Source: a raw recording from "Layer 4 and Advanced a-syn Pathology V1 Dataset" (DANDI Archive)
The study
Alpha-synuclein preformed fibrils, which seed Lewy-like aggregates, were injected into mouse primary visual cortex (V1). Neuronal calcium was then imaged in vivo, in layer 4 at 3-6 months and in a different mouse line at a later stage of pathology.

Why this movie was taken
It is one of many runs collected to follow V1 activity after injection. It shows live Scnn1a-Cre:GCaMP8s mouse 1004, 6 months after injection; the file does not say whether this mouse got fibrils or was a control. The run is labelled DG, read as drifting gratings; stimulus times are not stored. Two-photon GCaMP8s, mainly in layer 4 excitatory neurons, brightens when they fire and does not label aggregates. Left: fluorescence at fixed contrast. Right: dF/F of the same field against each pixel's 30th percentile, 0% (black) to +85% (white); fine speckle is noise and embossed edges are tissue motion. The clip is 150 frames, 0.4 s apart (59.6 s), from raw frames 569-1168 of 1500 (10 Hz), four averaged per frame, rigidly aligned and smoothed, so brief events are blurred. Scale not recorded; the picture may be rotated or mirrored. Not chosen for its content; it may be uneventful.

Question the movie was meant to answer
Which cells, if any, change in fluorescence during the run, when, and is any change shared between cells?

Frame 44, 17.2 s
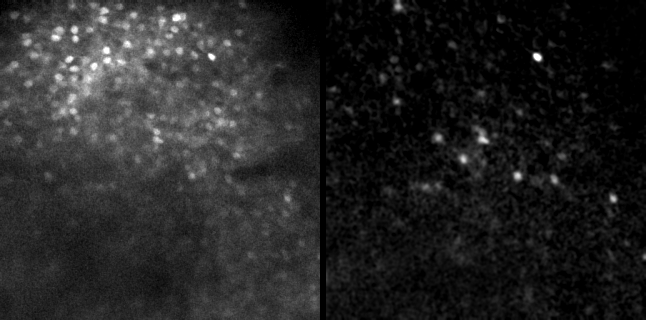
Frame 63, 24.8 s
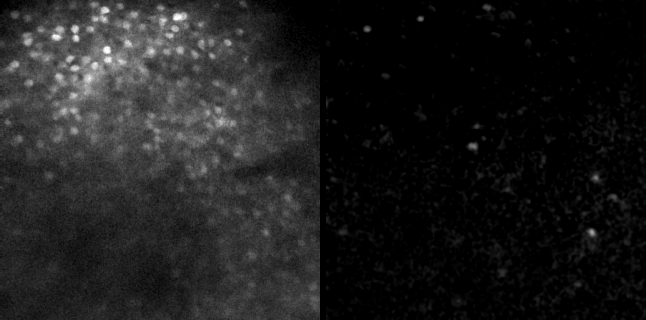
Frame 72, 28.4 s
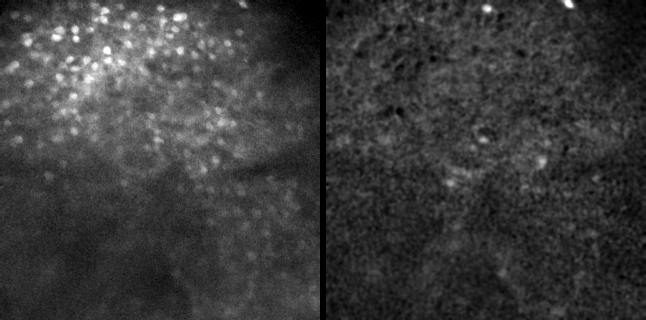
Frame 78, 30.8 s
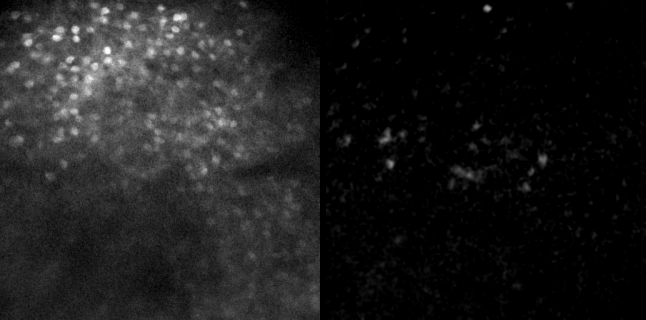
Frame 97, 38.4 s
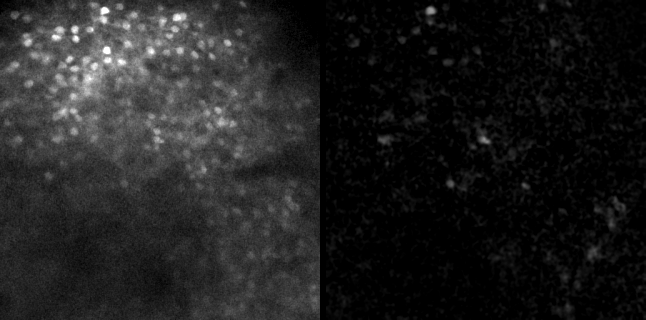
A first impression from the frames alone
A margin microgroup is reused several times, with part of its 13–18 s membership returning at 56 s. The frames show a bright margin soma at the same place at 15–20 s, about 26–28 s, 38–39 s and 56–59.6 s. At 56.0 s its upper neighbour and a lower partner, which matches the cell leading at 13.6 s, are also raised. At least one other member of the earlier group does not clearly return. The notes describe these as successive responders, but they look like repeated use of one local set. Reactivated ensembles are known in V1; whether this one reflects common tuning or local recurrent links is inference.

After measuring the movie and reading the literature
Same visual-cortex cells light up together twice
In a one-minute recording from mouse visual cortex, 12 of the 31 nerve cells that brightened around 15 seconds brightened together again at 56 seconds, and one bright cell also joined a largely different group at 26 and 38 seconds, most simply because similar visual patterns were shown again, although the pattern times were not stored.

What could not be tested comes first: stimulus times are not stored and the cells could not be found in other runs, so why these cells return together is inferred.

What is seen is sound. A bright soma at the edge of the dense cluster brightens four times, at about 15, 26, 38 and 56 s, with abrupt rises and slow decays. At 56 s its upper neighbour and the lower partner that preceded it in the first episode brighten again; the partner is the same cell body. Members to the left, right and lower right do not return or return weakly. Leaked light is not the cause: at 26 s the bright cell rises as much as at 56 s, yet both partners stay flat. Averaging, display scaling and motion do not explain it.

The reading needs narrowing. Among 177 automatically found cells, 31 rise at 15 s and 19 at 56 s; 12 do both where 3.3 are expected. So most first-episode cells, 19 of 31, do not return. After correction for searching the whole clip p is 0.017; the 26/38 s pair (6 shared, 1.3 expected) reaches 0.001. My first correction gave 0.90, from a null that joined the clip's two ends.

It is not one microgroup used four times: 15/26 s and 26/56 s overlap at chance. Nor are there two cleanly separate sets, because 38 and 56 s share 6 cells where 2.3 are expected. And the first set is not confined to the margin: 6 cells more than 65 pixels away return (1.9 expected), whereas the second set is not significant that far out.

Why do they return? Population patterns recur at multiples of 4.0 s in this clip, also without the margin group, and in three of four other grating movies; the motion-affected one misses significance and the only spontaneous movie shows nothing. I infer a 4 s grating cycle. The 26/38 s pair is three cycles apart. The 15/56 s pair, 41-43 s apart, fits poorly, and this clip's onset rate and brightness lack a 4 s rhythm. Common tuning leads; internal reactivation or arousal remain possible for that pair. Recurrent wiring is untested.

Recurring, partly shared ensembles are known in mouse V1 (PMC8376248), as is weak clustering of similar tuning (PMC4974656). What is left is a layer 4 example from one clip of one mouse. Nothing here bears on alpha-synuclein, because its injection is unknown. Real, but ordinary.

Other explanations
1. Internally generated reactivation, about 18%. For: A pair off the 4 s grid; first A episode staggered over 11-16 s. Against: the clip's pattern recurrence follows a 4 s grid. Recurrent links are untested.
2. Arousal or running, about 10%. For: A spans the field; 38/56 s share cells; contrast rose at 15 s. Against: 15/26 and 26/56 s overlap at chance. No behaviour stored.
3. Focus or motion, under 5%. Shifts small; abrupt rise and slow decay. A small axial shift is not fully excluded.
4. Chance, about 2%: search-corrected p=0.017 for 15/56. The M-U-P triplet rests on two episodes only.
5. Spill-over from M, under 3% for U and P.
6. Processing: four-frame averaging blurs onset order and could merge events up to 0.4 s apart, but cannot make separate somata return together; dF/F scaling is bypassed by using the left panel; frame-wide brightness steps are bypassed by median removal. The 60 s excerpt limits set A to two episodes.

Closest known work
Nearest: PMC8376248 (opened at selected passages): repeated spontaneous and grating-evoked ensembles in mouse V1; about half of neurons belong to one stable ensemble and under 20% to more than one. Same: recurring co-active sets, partial membership, shared cells. Differs: layer 2/3, one repeated orientation, long recordings, no fibril study. Left as new: only that it is seen in a layer 4 line, in two episodes of one clip.
PMC4974656 (opened at selected passages): similarly tuned mouse V1 cells weakly clustered, length constant about 38 um; measures tuning, layer 2/3.
PMC7092962 (opened at selected passages): about 90% of layer 4 cells respond to gratings, with broader tuning; no ensemble analysis in what I read.
PMC8643497 (opened at selected passages): raised activity and whisking-associated correlations in somatosensory layer 2/3 after striatal fibrils; other area and site. This mouse's injection is unknown.
PMC11015011 (abstract only): stimulus ensembles in V1.

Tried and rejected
- Spill-over: rejected for U and P by the 26 s control.
- Motion, saturation, duplicated frames: not supported.
- A 6 s cycle suggested by M's onsets: no 6 s power in onset rate.
- A 4 s rhythm in onset rate or brightness of this clip: not found; seen only in pattern recurrence.
- One set reused four times: rejected, but full separation of the two sets also fails, since 38/56 s overlap is above chance.
- Whole-clip null with wraparound: faulty, replaced. The repeat counts against shuffles in a check are therefore not used.
- Shift null for the 4 s rhythm: keeps each cell's own rhythm, replaced by block shuffling.
- Same cells in other runs: no common field.
- Preserved onset order: P precedes M both times, but 0.4 s frames cannot resolve the second episode.

